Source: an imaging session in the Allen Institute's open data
# The rewarded neuron grew quieter while three neighbours took up the cue

For twenty minutes, one neuron in a mouse's motor cortex controlled the animal's access to water. When it fired, a spout moved towards the mouth. Such a cell usually becomes more active as the mouse learns. This one lost about two fifths of its activity, and after twenty successes in a row it began to fail about one trial in four.

A few of the cells around it, which earned nothing, went the other way. Three neighbours that had fired together at rest drifted apart when the task began, then regrouped and often burst at the start of trials. A fourth, mostly silent for six minutes, switched on within seconds and was still unusually active after the task had ended. The session shows activity in a small circuit shifting during a task without strengthening the one output that counted.

## The circuit and the task

Excitatory neurons in layer 2/3 of primary motor cortex combine input from sensory cortex, frontal cortex and thalamus. They excite one another and drive the deeper cells that send commands out of the cortex. A brain-computer interface picks one of them, the conditioned neuron, and gives its firing a direct consequence. The brain is not told which cell was picked.

In a published study of this task, the conditioned neuron's response grew about 2.2-fold within 40 trials, while most surrounding cells changed little (Daie and colleagues, 2026, bioRxiv preprint). That is an average over many sessions.

The mouse was a 16-week-old female whose excitatory neurons made the calcium indicator GCaMP6s, which brightens when a cell fires. Thirty hand-picked cells were followed about 19 times a second, 125 micrometres deep, near the top of layer 2/3. Activity is given here as a percentage of a cell's quiet baseline brightness. Nine of the cells were nearly silent and serve as a gauge of background glow from surrounding fibres.

Each trial began with the spout withdrawing and, 0.2 seconds later, a sound. Together these form the cue. Whenever the conditioned neuron exceeded a fixed threshold, the spout stepped closer, faster the brighter the cell. Nine steps within ten seconds made a hit, and a lick then released water. The next trial could not start until the neuron had fallen quiet. The mouse completed 74 trials, with about five minutes of rest recorded beforehand and seven afterwards. Six of the first ten trials also began with a free drop, and the reward was enlarged after the fifth trial.

Unusually, after every trial the rig triggered a period of light stimulation, lasting 1 to 9 seconds and typically 2.3. The records list an injection of an unnamed virus but do not say what the light was meant to act on. Imaging was blind during and just after it, which hides 23% of the task.

## The conditioned neuron lost activity, but the mouse did not lose water

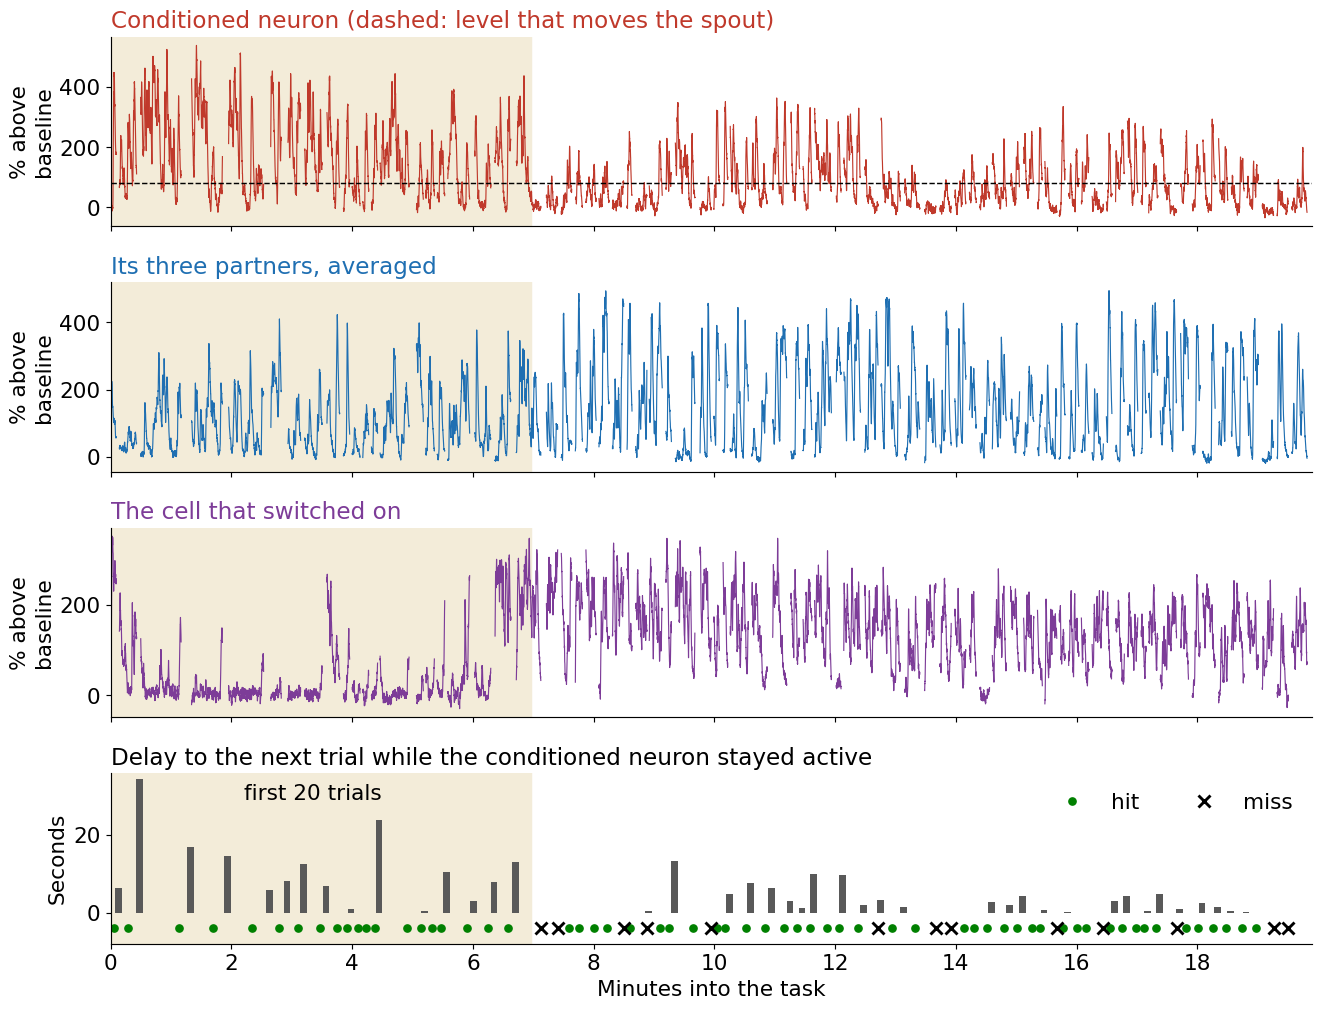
The conditioned neuron started out almost too active. During the first 20 trials, about seven minutes, it was above threshold for 71% of the visible time, and every trial was a hit. Over the remaining 54 trials it was above threshold for 37% of the time, and 41 trials were hits. The median hit took 2.7 seconds early and 3.7 later, with wide scatter. (The division at trial 20 was chosen afterwards, because the first miss came next. Part of the decline came earlier.)

Much of the early firing was useless or worse. It continued between trials, where it held back the next cue, once for 34 seconds. These delays took up 40% of the first seven minutes and only 12% of the remainder. The average delay after a hit shrank from 8.3 to 2.1 seconds. Shorter delays roughly made up for the misses, so the mouse earned 2.9 rewards a minute early and 3.2 later. The apparent gain comes from five slow opening trials, as trials 6 to 20 paid 3.6 a minute.

Fading of the image explains only part of the decline. The neuron's baseline dimmed by 17% over the task, and the silent cells by 3%. But measured against its own current baseline, its mean activity still fell from 167% to 97%. Restoring the lost baseline would have rescued only three or four trials.

Even the weakened neuron did far better than it would have at rest. Replayed through an approximation of the spout's rule, its resting activity would have won about a third of trials, both before and after the task once dimming is allowed for. Its activity in the later real trials won 65% under the same approximation.

Two explanations fit the decline. The task penalises firing between trials, so the circuit may have learned to hold the cell down. Or an initially aroused animal may simply have settled. The second needs no learning, and it suits the fact that the useful bursts shrank too. Thirst was probably waning as well, since licks per rewarded trial fell from a median of 25 in the first 20 trials to 17 in the last 27.

## Three partners came apart, then regrouped around the cue

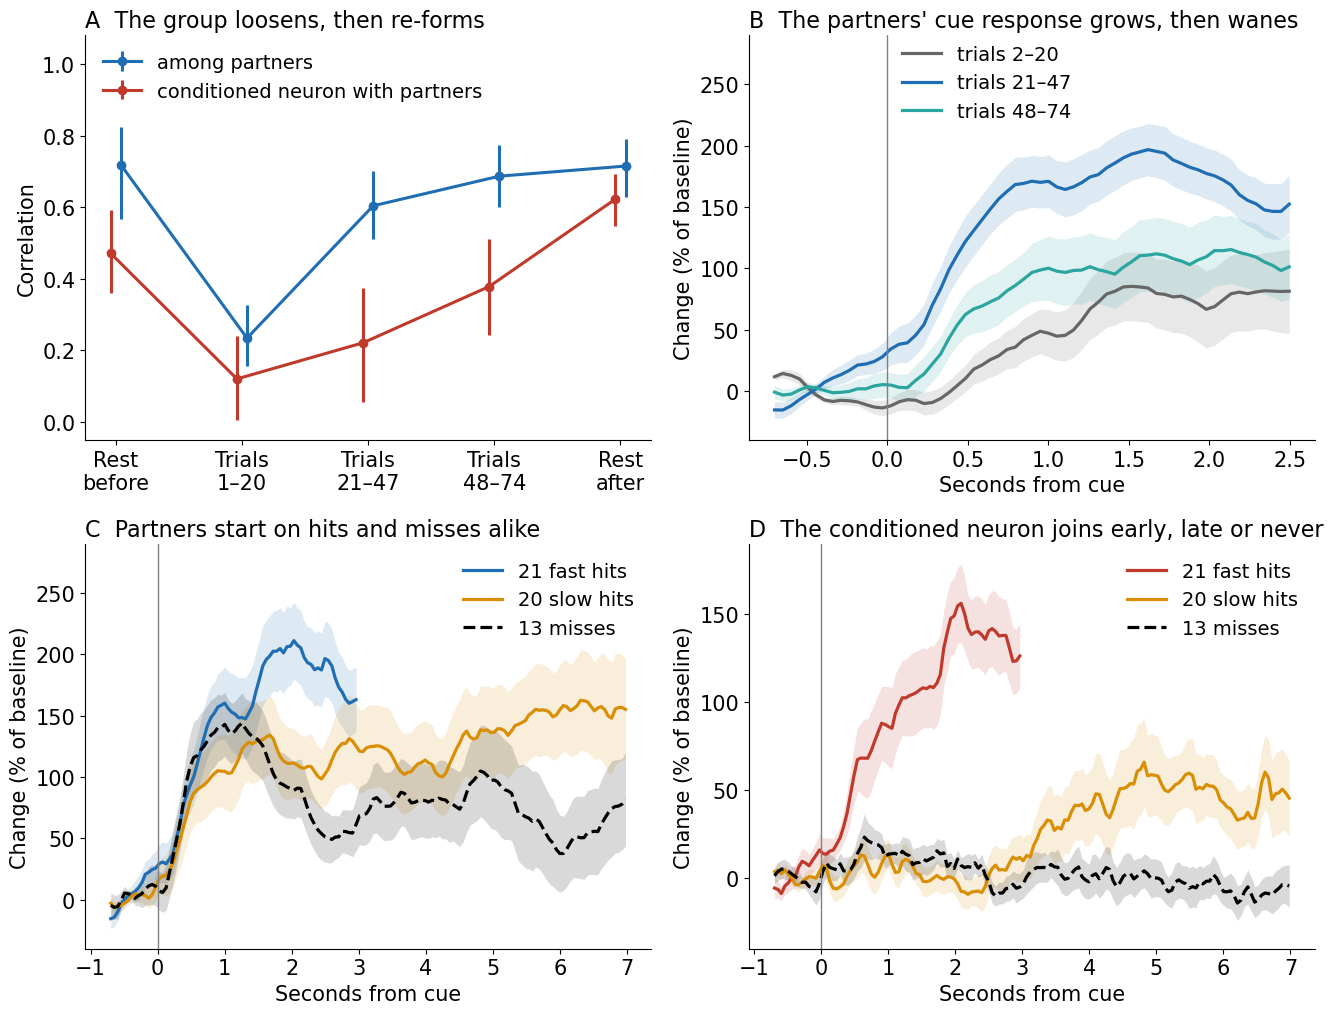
At rest before the task, three neighbours tended to fire in shared bouts, with an average correlation of 0.72 among them, where 1 would mean identical time courses. The conditioned neuron joined many of these bouts, correlating with them at 0.46. They are called its partners here, although nothing shows that they are connected to it.

When the task began, the group loosened (panel A). All three partners remained active, but their correlation fell to 0.23. It recovered to 0.60 in the middle of the task and 0.69 towards the end, and stood at 0.72 in the final rest. The conditioned neuron's correlation with them dropped to 0.12 and climbed back more slowly, reaching 0.38 late in the task.

The regrouping was more than a common reaction to trial events. With average responses to cue, water and light set aside, the partners' correlation still rose from 0.22 to 0.66. Allowing for brain motion and background glow changed it equally little. Their frame-to-frame noise was independent, so they are not one cell seen three times.

The re-formed group also answered the cue more strongly (panel B). Around a second after it, the partners rose by 32% of baseline in the early trials and by 122% in the later ones, when they reached half height in about 0.4 seconds. The background rose by less than 1%. Comparable quiet moments at rest were followed by rises of at most 21%, so the rule that trials start in a lull does not account for the response. Nor does the end of the light, since the partners waited when the cue was held back. Just five of the 30 cells reliably rose after the cue: the partners, the conditioned neuron and one other.

The conditioned neuron did not share in the gain. Its cue response was 64% early and 38% later, a difference within trial-to-trial scatter. In the last second before the spout arrived, the partners' activity grew from 168% to 292%, while its own fell from 212% to 166%.

Much of the partners' gain did not last. Their cue response peaked at 160% in the middle of the task and sank to 85% in the last 27 trials, no longer reliably above its early level. The increase is also clear only for the three together, and they were singled out after the fact.

A plausible mechanism is that the cue came to trigger a pattern the circuit already possessed. Work in monkeys suggests that rapid interface learning largely reuses existing patterns of joint activity (Golub and colleagues, 2018). The pattern here may accompany a movement or a shift of posture. One partner also fired strongly at the first lick on all six trials in which the mouse was slow to collect its water, which suits a cell tied to starting an action better than one tied to a sound.

## On misses, the partners started and the conditioned neuron did not follow

A miss might mean that the mouse ignored the cue. The partners argue against that. Their initial response was 131% on the 13 misses and 119% on the 41 later hits, with no reliable difference (panel C). The cue still reached this patch of cortex.

Low activity in the conditioned neuron is what defines a miss, but a poor start did not decide the trial (panel D). The cell rose after the cue by 75% on the 21 hits won within four seconds, but by only 7% on the 20 slower hits, no more than its 13% on misses. Slow hits were won by later firing. On misses the partners faded after about a second and a half, and two of the three were less active over the trial as a whole. Yet the group burst again on all 13, without enough firing in the crucial cell to bring in the spout.

Failure was followed by a stronger start. On trials after a miss, the partners' cue response was 189%, against 103% after a hit. It bought nothing measurable, as 75% of the former trials and 76% of the latter were hits. The difference could reflect greater effort after an error, or just a mouse that had not recently been drinking. It also inflates the growth described above, since all misses came late. Counting only trials that followed hits, the cue response still roughly tripled, though that difference is only borderline reliable.

One guess is that the brain had a handle on the group but only a loose grip on the single cell. Recruiting the group would then work often enough to be reinforced, without ever becoming reliable.

## The conditioned neuron trailed far behind its partners only before the task

At rest before the task, the conditioned neuron trailed its partners by about 1.4 seconds, with a plausible range of 0.8 to 2.4. Within the first ten trials the lag was already near zero, although the coupling was then weak, and in the later trials it was about 0.1 seconds. In the final rest, with no cue to align the cells, it remained short, at about 0.4 seconds with a range of 0 to 0.6. The neuron's resting correlation with the partners rose from 0.46 to 0.62, mostly because of this shift in timing.

A lag of more than a second is far too long for a synapse. It suggests that the neuron originally belonged to a later stage of each bout, and afterwards joined nearer the start. Daie and colleagues found that local connectivity does change with learning in this task. But a lag that vanished as soon as the task began is poor evidence of learning. A change in arousal, or in how the mouse fidgeted, would fit as well, and the first rest held only a handful of large bouts.

## One neighbour switched on and stayed on

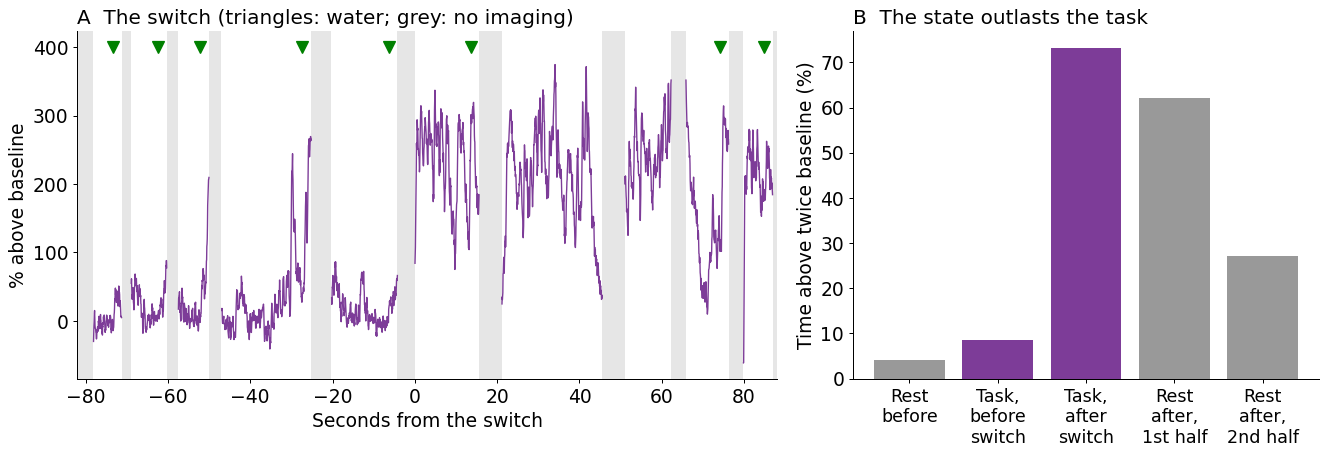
The most abrupt large change belonged to a cell outside the group. It fired strongly in the opening seconds of the task, then for six minutes was mostly quiet, with occasional brief episodes and a modest rise at drinking on 19 of the first 20 trials. Then, 6.4 minutes in, just after the nineteenth reward, it entered a state of nearly continuous activity. The time it spent above twice its baseline brightness jumped from 9% to 73%. Its average activity remained raised on 54 of the following 55 trials.

Its relation to the task changed too. It no longer rose at drinking, it had no cue response, and for the rest of the task it was essentially uncorrelated with the conditioned neuron and the partners, at between −0.12 and 0.06.

The state wore off slowly. The cell was active for 91% of the first few minutes after the switch and 67% of the last few minutes of the task. In the final rest the figure was 62% for the first half and 27% for the second, against 4% at rest before the task.

A slip of the image is an unlikely cause. Estimated brain position differed by less than a micrometre across the switch, and the silent cells changed by 2% of baseline while this one rose by 189%. Its signal kept fluctuating and repeatedly returned close to the old baseline, which a steadily calcium-loaded, dying cell would not be expected to do.

The switch came about 35 seconds before the start of the first missed trial, near the time when the partners took up the cue. That hints at a single change of state, perhaps a new posture or a shift in neuromodulation, which released this cell and withdrew drive from the conditioned neuron. A lasting rise in the cell's own excitability is another possibility. The onset came at the end of a light period, so the light is a candidate as well. A single coincidence cannot separate these.

## Drinking handed activity from one set of cells to another

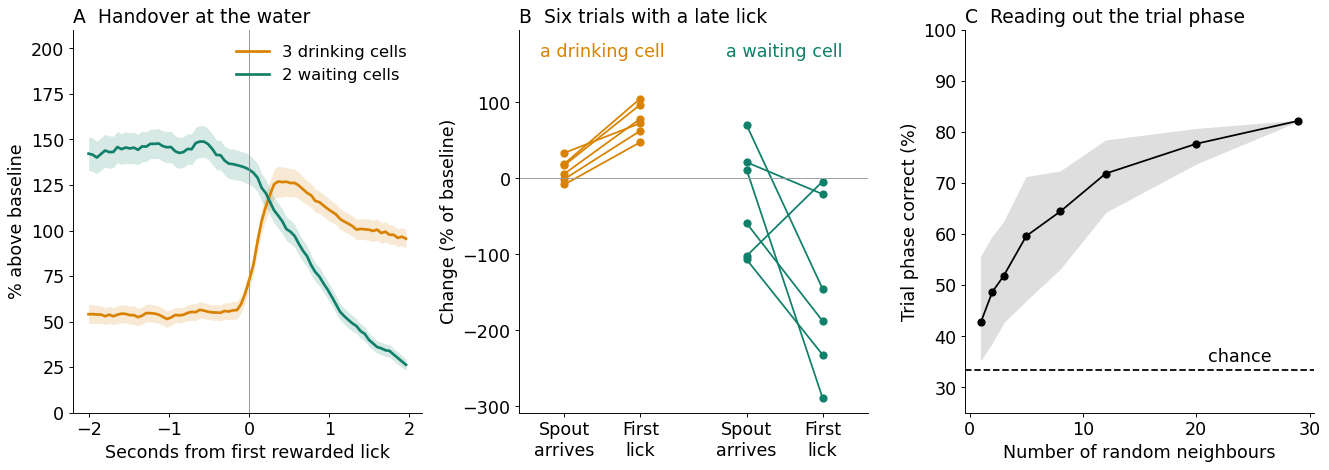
Against these slow changes, much of the response to water held steady through the task. As the mouse began licking, at about seven licks a second, three cells rose by 45 to 72% of baseline, reaching half height within about 0.2 seconds. Three more rose by 15 to 19%. The background rose by 5% or less.

Five cells fell clearly. Three were the conditioned neuron and two of its partners, whose bursts were ending anyway. The other two were "waiting" cells, active for long stretches before the water came. One dropped from 197% to 42% within two seconds, and the other from 87% to 16%. Each fell on at least 59 of the 61 rewarded trials. Because the indicator itself takes a second or more to fade, their firing probably stopped almost at once.

On six trials the mouse left the spout untouched for 2 to 10 seconds after it arrived, which separates success from consumption. The most reliable drinking cell rose by 11% at the spout's arrival and by 77% at the first lick. The stronger waiting cell fell by 28% at arrival and by 146% at the lick, though less consistently. The handover thus followed drinking more closely than the achievement of the goal. Licking and water came together, so movement and reward cannot be told apart.

A plausible mechanism is that input related to licking excites one set of cells and, through local inhibitory neurons, suppresses another. Inhibitory cells were not imaged, and the waiting cells may simply have lost their drive.

## A few neighbours revealed the phase of the trial, but not the rewarded signal

One second of activity was usually enough to tell whether the mouse was awaiting the cue, bringing in the spout or drinking (panel C above). On trials set aside for testing, with chance at 33%, one random neighbour gave the right answer 43% of the time. Five gave 60%, twelve gave 72% and all 29 gave 82%. Three well-chosen cells matched twelve random ones. The nine nearly silent cells together reached 52%, so some of this information is diffuse and may come from background fibres.

The same neighbours were much poorer at predicting the conditioned neuron from moment to moment. Together they accounted for 36 to 37% of its variation at rest, none in the first 20 trials and 18% later. During the task, most of what drove this cell was not shared with the neighbours sampled.

## What remains open

These are 30 selected cells in one mouse on one day, and its earlier training is unknown. No measures of pupil, posture or limb movement were available. Movement-related activity is widespread in the mouse brain and strong in motor regions (Wang and colleagues, 2025, Nature Neuroscience), so a change in what the animal was doing could underlie several of the findings without any local synapse changing.

The light is the other unknown. Longer light periods were not reliably followed by more activity in any cell, by longer delays or by slower trials. But no trial went without it, so a constant or cumulative effect cannot be excluded. A short recording between the first rest and the task also held nine similar blind periods, presumably tests of the light. The partners came out of five of the first six more active than they went in, so the light, or the mouse's reaction to it, may be able to drive them.

The session shows that success rate, reward rate and the activity of the rewarded neuron can part ways. The hit rate fell, the flow of water held, and the clearest gains in activity were in a few cells that had no control over the spout.

